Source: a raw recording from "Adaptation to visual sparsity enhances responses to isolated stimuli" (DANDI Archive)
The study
The authors image genetically targeted neurons of the motion-vision pathways in the optic lobe of living, head-fixed Drosophila while the fly views light and dark patterns. They ask how these neurons adapt to stimulus sparsity, that is, whether contrast changes are rare and isolated or dense.

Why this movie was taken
It is one of many recordings collected across cell types of the ON (brightening) and OFF (darkening) pathways, and was not chosen for what it shows; it may be uneventful. A female, 2-7 days old, expresses the calcium sensor GCaMP6f (brighter = more calcium) in a subset of direction-selective T4/T5 neurons (SPARC labelling; R59E08 SPARC-D-GC6f, R42F06, nSyb-PhiC31). Top panel: fluorescence. Bottom panel: change from each pixel's median in the clip (grey none, white brighter, black dimmer). One plane, one minute (0-59.69 s, 195 frames, about 0.31 s each) starting 1.6 min into a 17 min recording; 4 raw frames averaged per frame, background subtracted and smoothed. Timing uses the stated 13 frames/s; the file also carries a conflicting rate of 3. Stimulus identity and times, and the scale, are not recorded. Speckle is photon noise; paired black and white edges may be tissue motion, faint stripes stray stimulus light. Motion and bleaching were not further corrected.

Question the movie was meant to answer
Does calcium in the labelled T4/T5 neurons change during visual stimulation, and if so where in the field, when, and in which direction?

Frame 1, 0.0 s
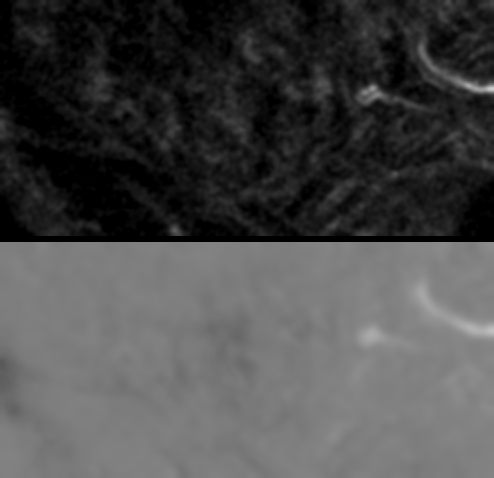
T4 and T5 neurons compute the local direction of motion in the fly's optic lobe. From other work, T4 dendrites in the medulla gather ON (brightening) signals and T5 dendrites in the lobula gather OFF (darkening) signals. Each cell compares inputs from neighbouring points in visual space that differ in timing and sign, so it depolarises most for its preferred direction. Calcium then enters through voltage-gated channels, and axons carry the signal to one of four direction-specific lobula plate layers. SPARC restricts GCaMP6f to a subset of these cells, so individual processes can be followed while the experiment asks whether responses depend on how sparse contrast changes are.

At this moment most of the tissue is dim and near its median, consistent with sparse labelling and low resting calcium. Two structures stand out: a smooth, curved process, and a compact swelling trailing a thin neurite, perhaps a terminal or a small cell body. Both sit above their own clip medians, without the paired edges a sideways shift would leave. They may be carrying elevated calcium, but later bleaching or a change of focus could produce the same difference. Neither T4 nor T5 identity can be assigned from shape here, and one frame cannot establish a visual response.

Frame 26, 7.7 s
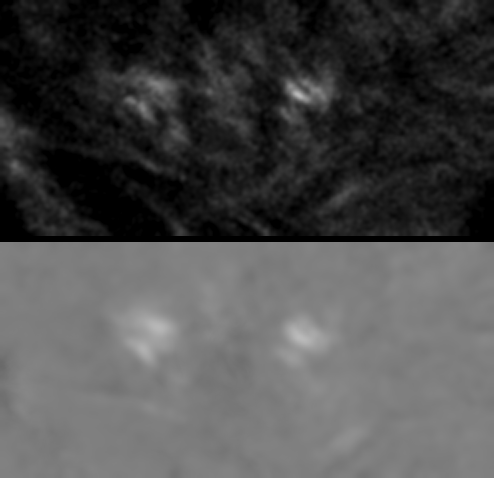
Separate groups of labelled processes load and clear calcium in turn over the first two seconds, rather than the whole population rising together. The swelling from the first note brightens about two and a half times by 0.3 s and is nearly back by 1.5 s, while the curved process fades beside it, so bleaching cannot explain them. A tufted arbor peaks near 1.2 s, fine looping processes and a bundle of neurites below it near 1.5 s, and thin neurites at the neuropil margin by 2.2-2.5 s. This order runs across the field in one direction. Neighbouring T4/T5 cells sample neighbouring points in visual space, so something moving past the eye would recruit them this way, though that is a guess without stimulus times. Most groups fall back within about a second, a decay GCaMP6f can follow once calcium entry stops, but the margin neurites stay raised until about 6 s, perhaps through repeated or prolonged drive.

After a quiet spell, two separate patches rise above their medians from 7.4 s. Local contrast changes could recruit different cells like this, but spontaneous activity fits too. Focus wavers slightly from frame to frame without moving these patches.

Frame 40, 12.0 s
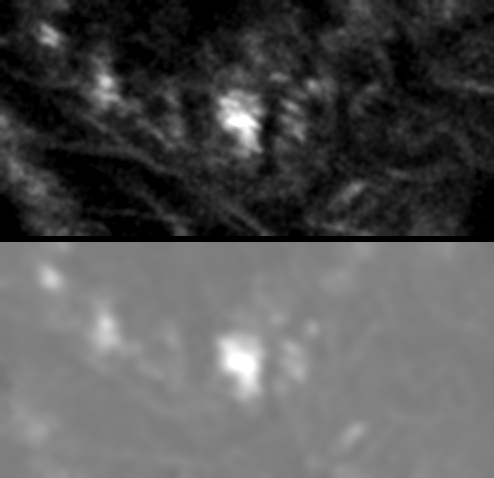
The central arbor holds raised calcium for about three seconds, then activity passes to a different set of T4/T5 processes within about half a second. From 8.3 s its branching tuft sits steadily above its median, without pulsing, until 11.1 s, while the patch beside it fades by about 10.5 s. One compact spot, possibly a presynaptic swelling, rises sharply by 9.2 s and then partly relaxes while the tuft keeps its shape, which fits local calcium entry and partial clearance. Steady calcium that outlasts GCaMP6f's own decay suggests sustained or repeated entry, as if the cells' input were held constant.

By 11.7 s a beaded column and a crescent toward the field edge have lit up, and at 12.0 s the tuft has given way to a very bright, broader patch overlapping the compact spot. The patch more than triples in 0.9 s, a rapid loading of one or a few cells' processes. Fine neurites sharpen too, so a small focus change may add to it, but the layout of weakly labelled tissue is preserved, which favours activity moving between cells. Visual drive would suit this switch but cannot be shown.

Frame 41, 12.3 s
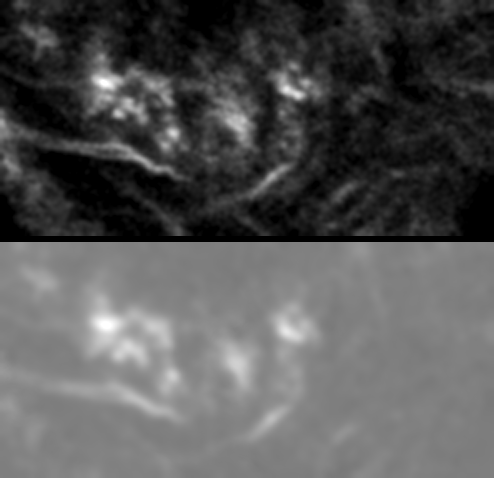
Calcium activity now moves to other labelled cells. Within one 0.31 s frame, a cluster of puncta lights up on one side of the central patch and a tuft on the other. A long neurite brightens below the cluster, and an oblique one brightens in line with the tuft, joined to it by a faint column. Such a neurite and tuft brightening together would fit depolarisation opening calcium channels throughout one T4/T5 cell, though continuity is unproven and the puncta are only possible presynaptic swellings.

The central patch keeps its place but loses about half of its excess brightness, which is fast yet plausible for GCaMP6f once calcium entry stops. That patch, the bright spot at the cluster's edge and several dim processes barely shift, so large sideways motion is unlikely. Neighbouring groups following one another at this speed would fit a pattern moving across their receptive fields, but without stimulus times this is a guess.

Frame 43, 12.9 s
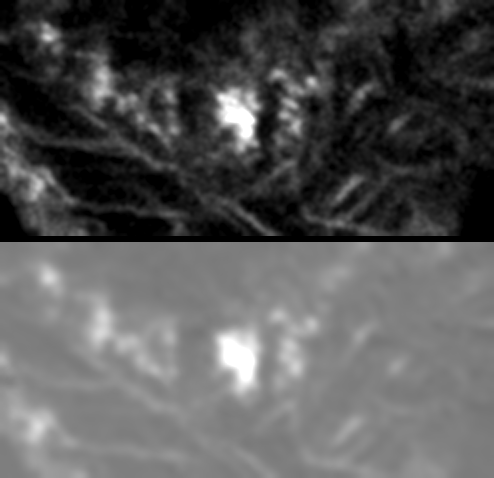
Calcium in the central patch rises again just as its neighbours fall, so adjacent T4/T5 groups are probably being driven alternately. The patch stays dim and diffuse through 12.6 s, then becomes by far the brightest structure within one frame, 0.9 s after its previous peak at 12.0 s. Over the same step the puncta cluster, strongest at 12.6 s, loses more than half of its signal, and the looped tuft dims to beads spread down its column. Fresh calcium entry in one group as another clears would produce this exchange, and GCaMP6f is fast enough to show it.

Thin neurites also appear or sharpen across the field, so a slight focus change adds detail. Movement through depth alone could swap one set of arbors for another, but weakly labelled tissue keeps the same layout. A pattern moving over neighbouring receptive fields remains the simplest guess, and the repeat after about a second hints that the pattern itself repeats. The patch's brightness, far above that of other processes, suggests a strongly active cell, though dense labelling could contribute.

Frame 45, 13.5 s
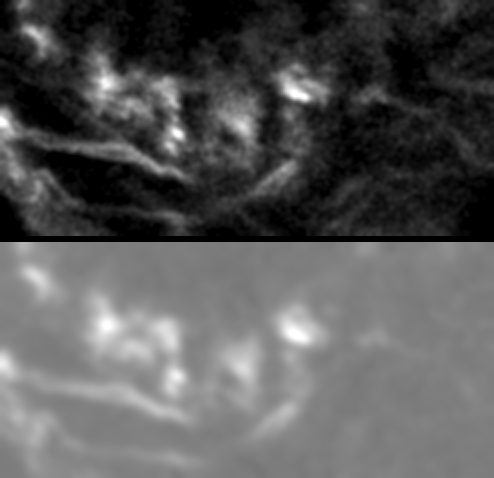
The T4/T5 groups keep exchanging activity: the central patch clears calcium while the groups on either side load it again. The column at the cluster's outer edge flares at 13.2 s, and the inner puncta, the compact spot atop the tuft, the long neurite and the oblique neurite follow at 13.5 s, when the patch is near its minimum. The order is the same as in the previous second: patch, then outer column, then puncta and tuft. A cell cannot load its neighbours' GCaMP6f, so an ordered sequence like this points to inputs arriving at each group in turn, as a moving pattern would deliver them.

The spots that flare far outshine their surroundings and may be presynaptic swellings, where calcium entry would trigger transmitter release. The patch's blurred form at its minimum is partly low signal and partly a slightly softer focus in this frame. Depth motion is not excluded, but it would have to bring each group in at its own time. The stimulus is not recorded.

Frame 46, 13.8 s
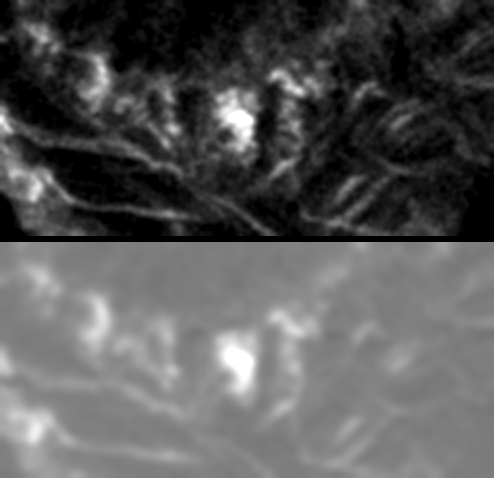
Calcium in the central patch surges for a third time, so the exchange between T4/T5 groups is a rhythm with a period of about one second. Within one frame the patch regains its compact, very bright form, while the puncta cluster dims, the compact top of the tuft fades and its column breaks into beads. The peaks at 12.0, 12.9 and 13.8 s fit repeated depolarisation of the same cells, each followed by partial clearance before the next pulse. Calcium does not return to rest in between, because GCaMP6f and the cell's own buffers are too slow to empty within half a cycle.

In other work T5 cells follow a grating at its temporal frequency, each depolarising when a bar passes its receptive field (PMC8371135). Drifting stripes would therefore give a pulse of this kind, with neighbours peaking at different moments. Rocking of the brain is an alternative, but the groups do not simply swap between two views, since the outer column peaks between the patch and the puncta. The stimulus itself is not recorded.

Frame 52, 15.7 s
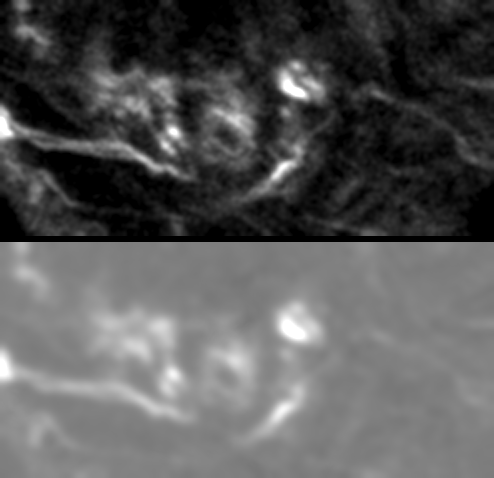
The T4/T5 groups keep pulsing once a second, each at its own phase. The central patch peaks again near 14.2 and 15.1 s. The outer column follows about a quarter of a second later, and the puncta, tuft and oblique neurite about half a second after the patch. More than half of all the fluctuation in the field over these four seconds lies at one cycle per second. This staggering is what drifting stripes would produce in cells that look at neighbouring strips of visual space. The peaks stay at similar heights, so the responding cells show little adaptation over four cycles.

Brain movement is a weaker explanation. Tissue that responds little keeps its layout, and rocking through depth would give two alternating views instead of several groups peaking in sequence. Small movement locked to the same rhythm cannot be excluded.

At 15.7 s the patch is a weak ring at its trough, while the tuft's compact top, the long neurite and the oblique neurite are as bright as they have been, at their expected phase. These processes probably took up calcium on every cycle and retained some of it.

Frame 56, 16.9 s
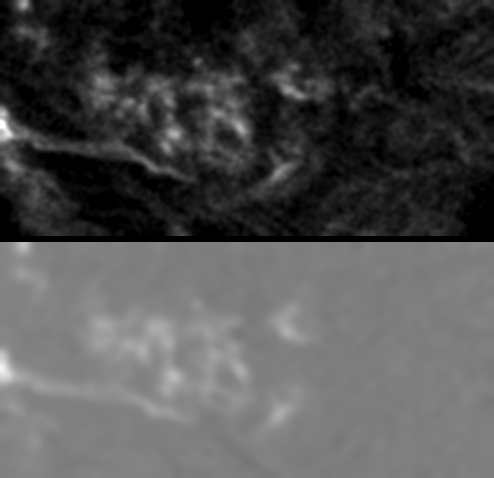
The once-a-second pulsing stops, and calcium clears from most of the T4/T5 groups. The central patch should have surged again near 16.0 s but instead falls to a ring that keeps dimming. The puncta and the tuft's compact top were at a peak at 15.7-16.0 s and then decline over about a second while keeping their places. GCaMP6f can follow such a fall as pumps and buffers remove calcium once entry slows. The outer column flares once more at 16.6 s and fades.

Clearance is not uniform. The oblique neurite and the bright spot at the far end of the long neurite stay strong to about 17 s, longer than the indicator's own decay, so calcium entry there probably continued for a while. Their persistence also makes bleaching unlikely. Pulsing began near 12 s and lasted about four seconds, then ended in all groups together. That would suit a moving stimulus that stopped, or stood still, but its timing is not recorded. Focus wavers slightly between frames without hiding these falls.

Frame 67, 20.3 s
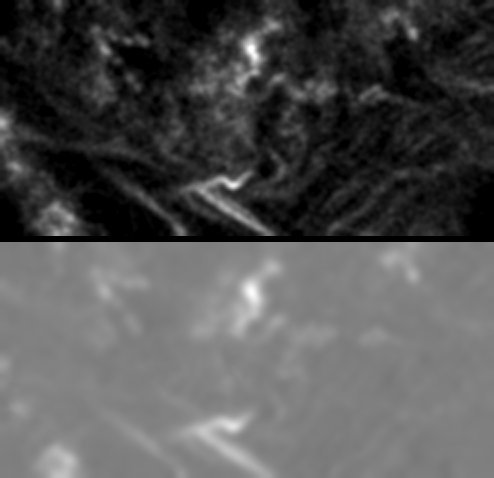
The first set of T4/T5 processes finishes clearing calcium by about 19 s, and then a largely different set switches on. The long neurite, the bright spot at its end, the puncta, the central ring and the oblique neurite all dim in place. This two-second fall is slower than GCaMP6f's own decay, so calcium entry probably tapered off rather than stopped at once.

At 19.7 s, about eight seconds after the previous onset, small puncta beside a tuft and the end of the long neurite brighten. A short hooked process flashes at 20.0 s. By 20.3 s a beaded process, a forked neurite, one limb of the tuft and a rounded body across the dark gap, possibly a soma, have lit up. The central patch that dominated the earlier episode stays near rest. Weakly active neurites on the far side keep their places, so this is new calcium entry in other cells rather than a new plane. A stimulus moving in another direction would recruit a different T4/T5 subtype in this way, but that is a guess.

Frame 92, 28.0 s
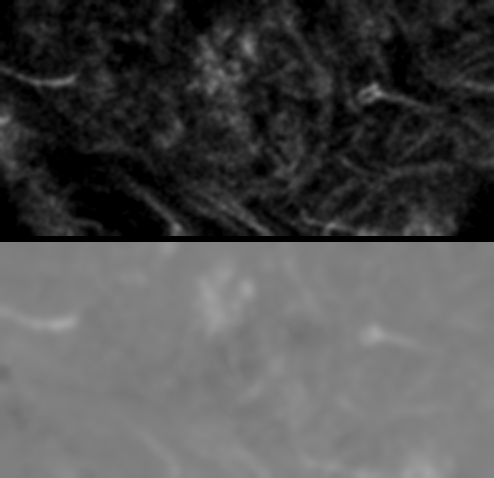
A second set of T4/T5 groups pulses once a second for about four seconds, clears, and is followed by a third episode. From 20 to 24 s a tuft lying beside the earlier central patch, the cluster at the field edge, the rounded body below it and the forked neurite all rise and fall at one cycle per second. They keep separate phases: the tuft's two limbs peak about a third of a cycle apart, so its bright form appears to change from one limb to the whole arbor and back. The swelling with its trailing neurite also joins, mainly from 21 to 23 s.

Pulsing ends at 24.0 s. The forked neurite falls to rest within a second, and the edge cluster and rounded body fall below half in about a second. The tuft instead holds about two fifths of its calcium until 26 s, so entry there probably continued. A pair of far-side neurites brightens as the others fall.

Near 28.0 s, again eight seconds after the last onset, the swelling and a curved process near the field edge brighten. This curved process lies on the opposite side of the field from the one in the first note, so it belongs to another cell. Two episodes of pulses at a fixed interval argue strongly for a timed visual stimulus.

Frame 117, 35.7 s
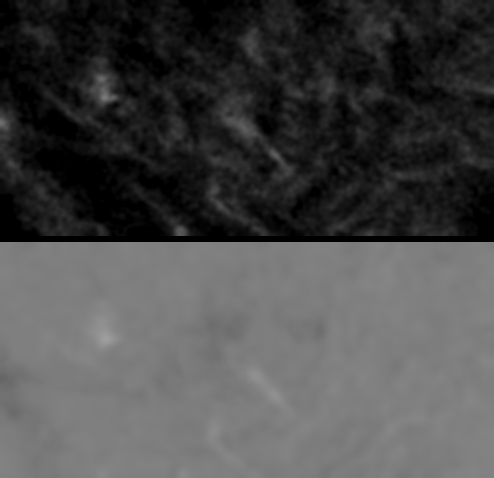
A third episode of once-a-second pulsing runs for four seconds, and then the T4/T5 population falls silent. From 28 to about 32 s the swelling with its neurite, the forked neurite, the oblique neurite beside the dark gap and the tissue across the gap with its hooked process rise and fall at one cycle per second. They peak at different moments, so single frames show different combinations. The tuft from the previous episode responds again, but at a fraction of its earlier strength. Such partial overlap would be expected if the stimulus now drives mainly another direction-tuned subtype.

Between 32.0 and 33.2 s these processes dim in place. The swelling loses most of its signal within about half a second and the rounded body within a second, which GCaMP6f can follow once entry stops. The central patch then sits slightly below its median, which need only mean rest after an active clip, not inhibition.

By 35.7 s a patch toward the field edge and a short central neurite brighten, again eight seconds after the previous onset. A stimulus schedule now explains the timing better than spontaneous activity does, though no log confirms it.

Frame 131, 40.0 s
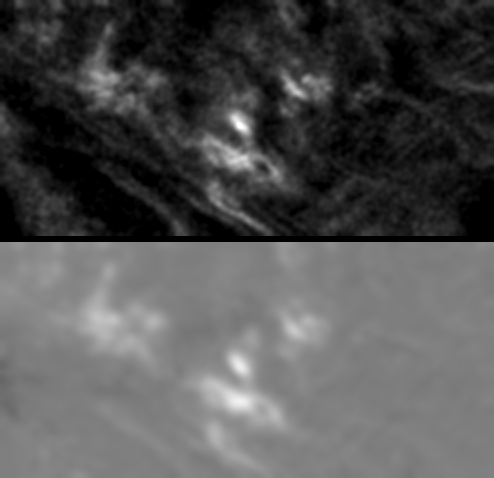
A fourth episode drives the T4/T5 groups at one cycle per second from 36 to about 40 s. The central patch, tripled by 36.0 s, pulses with the kinked neurite below it, the tuft beside it, the arbor toward the field edge and the swelling. The margin neurite peaks at intervals of about one second, roughly a quarter of a cycle after the patch, with the tuft and edge arbor later still. Frames taken at different points of the cycle therefore look like two or three different views, although the same cells are present throughout. This set overlaps the one active from 12 to 16 s but is weaker, with the margin neurite and swelling now prominent. A stimulus that partly shares the earlier group's preferred direction could do this, as could a second T4/T5 subtype sampled at the same place.

At 40.0 s the pattern changes. A compact spot and the branches below it become brightest, and the edge arbor makes its largest rise. The cells may be responding to the end of motion or to a last bar standing in their receptive fields, which is a guess.

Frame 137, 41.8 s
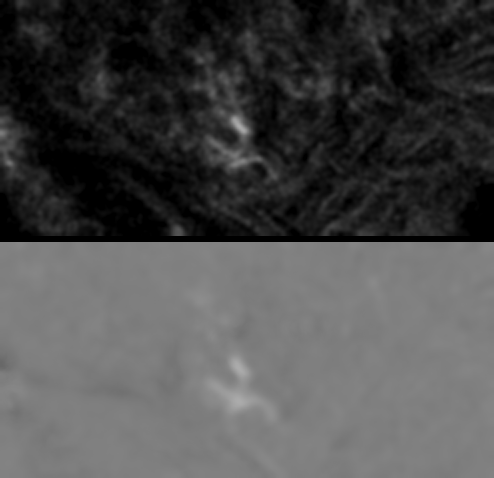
Pulsing stops and calcium clears from the groups that had been active together, each at its own pace. The arbor toward the field edge falls to about a quarter of its excess by 40.6 s and close to its median soon after, and the tuft on the far side of the patch follows, fast but within reach of GCaMP6f once entry stops. The compact spot and the branches below it stay strong through 40.6 s, then dim steadily in place until 41.8 s. They show no further once-a-second surge, so their calcium entry probably tapered off later, or they started with a larger load.

A curved link appears to join the compact spot to the branches, and they decline together. That suggests one cell's processes, with calcium filling them as a whole, rather than entry confined to a presynaptic swelling.

A straight neurite that flares at 40.6 s brightens as the others fall, so it may respond to the end of the stimulus. As before, the drive ended about four seconds after it began.

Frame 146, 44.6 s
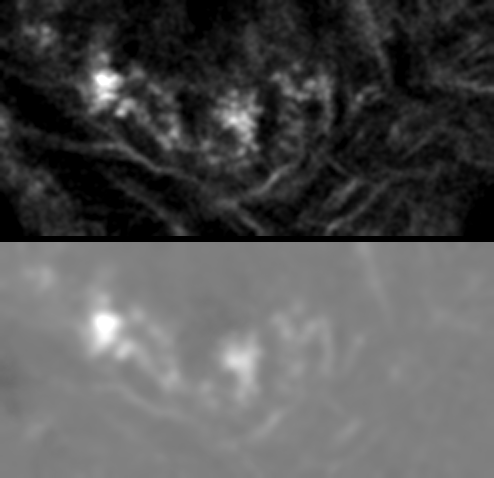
The T4/T5 groups that led the 12 s episode switch on again, in the same order. The compact spot and the branches below it dim in place until 43.1 s, when almost nothing stands above its median. At 44.0 s, eight seconds after the previous onset, a crescent toward the field edge and a beaded column brighten just as they did at 11.7 s. At 44.3 s the central patch leads, as at 12.0 s, and at 44.6 s the edge arbor overtakes it while the patch dims slightly and breaks into grains, possibly presynaptic swellings. The same sequence thus returns after about 32 seconds, which is four of the eight-second intervals.

A brain that moved in depth would not replay a sequence frame by frame at such a delay. The most economical explanation is a stimulus set of four presentations that has come round to its start, with each driving its own group of direction-tuned cells. Slight focus waver changes how sharp fine neurites look but not which groups are active.

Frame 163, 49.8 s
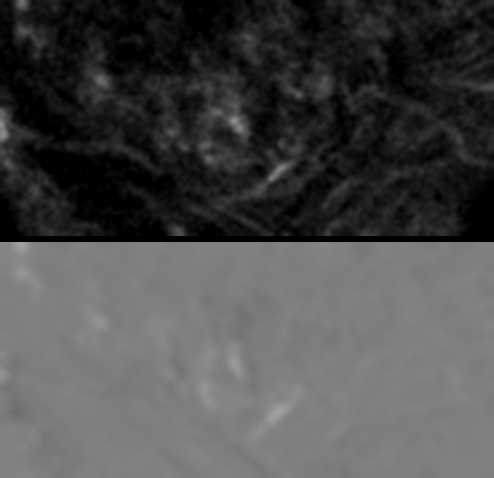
The same T4/T5 groups pulse once a second until about 48 s, then clear together. The central patch peaks at 44.3, 45.5, 46.5 and 47.4 s, the outer edge column within about a quarter of a second after it, and the puncta and tuft about half a cycle later. This is the order and spacing seen between 12 and 16 s, and the pulse map over the field closely matches that earlier one. Repeated depolarisation of the same cells therefore explains their long bright period, and there is no need for one sustained calcium entry. The edge arbor does not fade early but keeps peaking until 47.7 s.

At 48.0 s pulsing stops. The central patch becomes a ring that dims in place, its excess halving in roughly half a second and nearing its median by 49.8 s, as calcium entry ends. The oblique neurite fades more slowly and the spot at the edge of the field persists, as they did after the earlier episode. A reproducible response in the same cells to the same four-second drive is strong evidence for visual input, although the stimulus is not logged.

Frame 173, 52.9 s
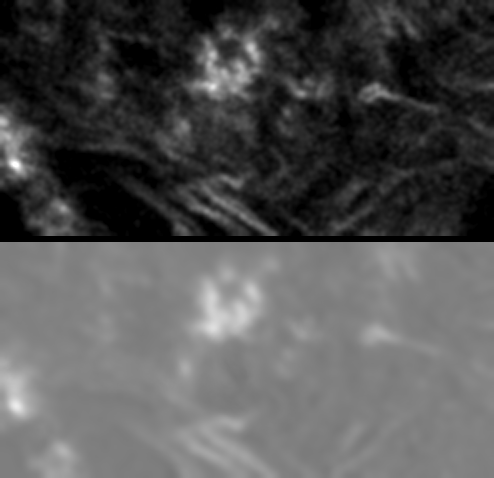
The central T4/T5 processes finish clearing, and then the set that was active from 20 to 24 s switches on again. The ring and oblique neurite weaken through 51.4 s, with the ring clearing more slowly than the neurite. At 52.0 s, eight seconds after the previous onset, a beaded tuft lights up beside the ring together with the edge cluster. An intense hooked process flashes at 52.3 s. At 52.6 s one limb of the tuft, the forked neurite, the swelling and a beaded branch brighten, and by 52.9 s the tuft stands out in its open form and the edge cluster is stronger.

Each of these steps matches a frame from 19.7 to 20.6 s, about 32 seconds earlier, including the brief flash of the hooked process. So precise a replay cannot come from depth motion and is unlikely to be spontaneous. The cells are probably answering the same stimulus, and the sequence in which they load calcium reflects when it reaches each receptive field. The change of the tuft's form is then a change in which of its branches are active.

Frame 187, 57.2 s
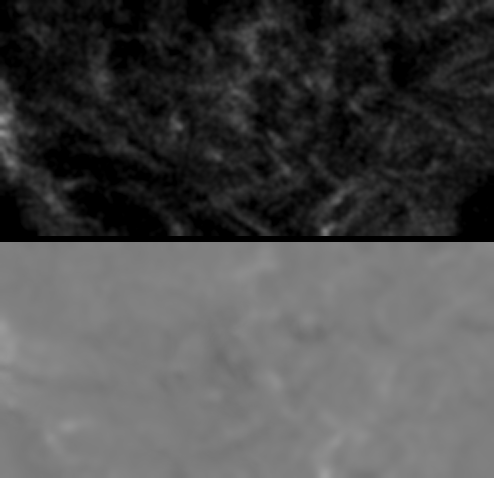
The recurring T4/T5 set pulses once a second until about 56 s, then falls quiet. The tuft's open and compact forms alternate because its two limbs peak about a third of a cycle apart, and a beaded branch near the neuropil edge peaks with the compact limb. The forked neurite, rounded body and edge cluster also pulse, each at its own phase, and the map of these pulses closely matches the one from 20 to 24 s. The rounded body and edge cluster grow over successive cycles as calcium adds up, while the swelling falls away after 54.8 s, ahead of the other groups.

Pulsing ends at 56.0 s. The forked neurite falls to rest within a second, and the tuft and rounded body lose most of their excess in the same time, as expected for GCaMP6f once entry stops. The edge cluster lags, as it did after 24 s. A pair of far-side neurites stays bright until 57.2 s as the others clear, again as at 24.3 s, perhaps because these cells respond to the end of the stimulus. The drive once more lasted four seconds.

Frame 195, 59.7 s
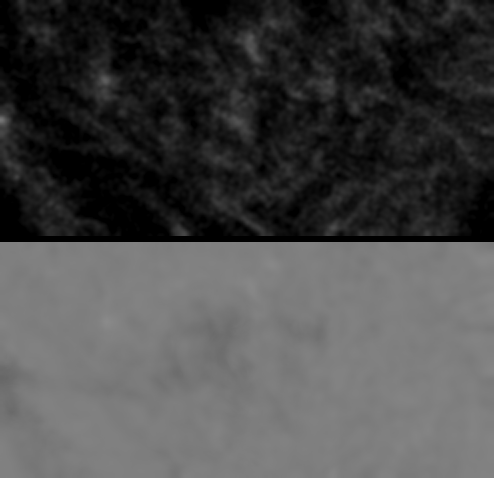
Calcium clears from the last active T4/T5 processes, leaving the labelled population near rest as the clip ends. The tissue at the field edge, across the dark gap, dims in place over about two seconds, and its small hooked process is lost by 58.5 s. The end of a neurite on the gap's other side stays visible, so fading of the whole view is unlikely. That fall is slower than GCaMP6f's own decay, so calcium entry may have tapered off there. Central processes sit slightly below their medians, which fits rest and need not mean inhibition. Faint brightenings at 59.4 and 59.7 s are too weak to call new activity.

Far-side neurites still blur and sharpen from frame to frame, yet no group pulses. The focus waver thus continues in quiet tissue without the once-a-second rhythm, which supports calcium, not movement, as the source of that rhythm in the active episodes. The clip closes in the pause where the eight-second schedule predicts one.

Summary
T4 and T5 neurons compute local motion direction; other work shows that T4 receives ON and T5 OFF signals. Depolarisation opens calcium channels, and GCaMP6f reports the resulting calcium. In the first two seconds calcium rises in one group after another across the field, and from 7.4 to 11.4 s several arbors stay raised without pulsing. Six episodes then start about every eight seconds (near 12, 20, 28, 36, 44 and 52 s). In each, groups pulse at one cycle per second for about four seconds, with neighbouring groups at different phases, and then clear over one to three seconds. Different episodes recruit different, partly overlapping groups. The fifth repeats the first and the sixth the second, about 32 s later and almost frame by frame. Alternating views that look like the brain rocking in depth are mostly different cells pulsing in turn. By 59.7 s, nearly all processes are at or slightly below their medians.

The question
Yes, very probably. Calcium in the labelled T4/T5 processes rises transiently, and its timing has the marks of visual drive: fixed eight-second spacing, four-second duration, a one-second pulse and replay after 32 s. In a related T5 study, gratings ran for 4 s with 4 s of grey between them (PMC8371135). Drifting stripes in several directions are therefore a good guess, but the file holds no stimulus log. The central patch, edge arbor, puncta and side tuft respond near 12-16 and 44-48 s. A separate tuft, the edge cluster, rounded body and forked neurite respond near 20-24 and 52-56 s. The third and fourth episodes each share part of one of these sets. Changes are increases followed by clearance; dips below median need not mean inhibition. Slight focus waver continues in quiet spells and does not carry the rhythm, though small stimulus-locked movement is not excluded. T4 and T5, and preferred directions, cannot be assigned. Times assume the stated 13 frames/s, which the round intervals favour.

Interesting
First, the four episodes recruit different groups and then the cycle restarts. In other work each lobula plate layer shares one preferred direction of grating motion (PMC5582866), so these groups may be direction-tuned subtypes. Confidence is high for the recurrence, moderate for the cause. Aligning the stimulus log to these onsets would test it.

Second, within an episode the central patch, outer column and puncta peak in a fixed order, about a quarter of a cycle apart, twice over. This may be the stripe pattern mapped onto neighbouring receptive fields. Confidence is moderate. Changing stripe width or speed should change the lags predictably.

Third, some processes outlast the pulsing: the oblique neurite after 16 and 48 s and the tuft after 24 s hold calcium longer than GCaMP6f's own decay, and other neurites brighten as pulsing ends. A standing pattern, a response to motion ending, or slow clearance could explain this. Confidence is low. Comparing grey pauses with stationary stripes, with voltage imaging, would separate them.

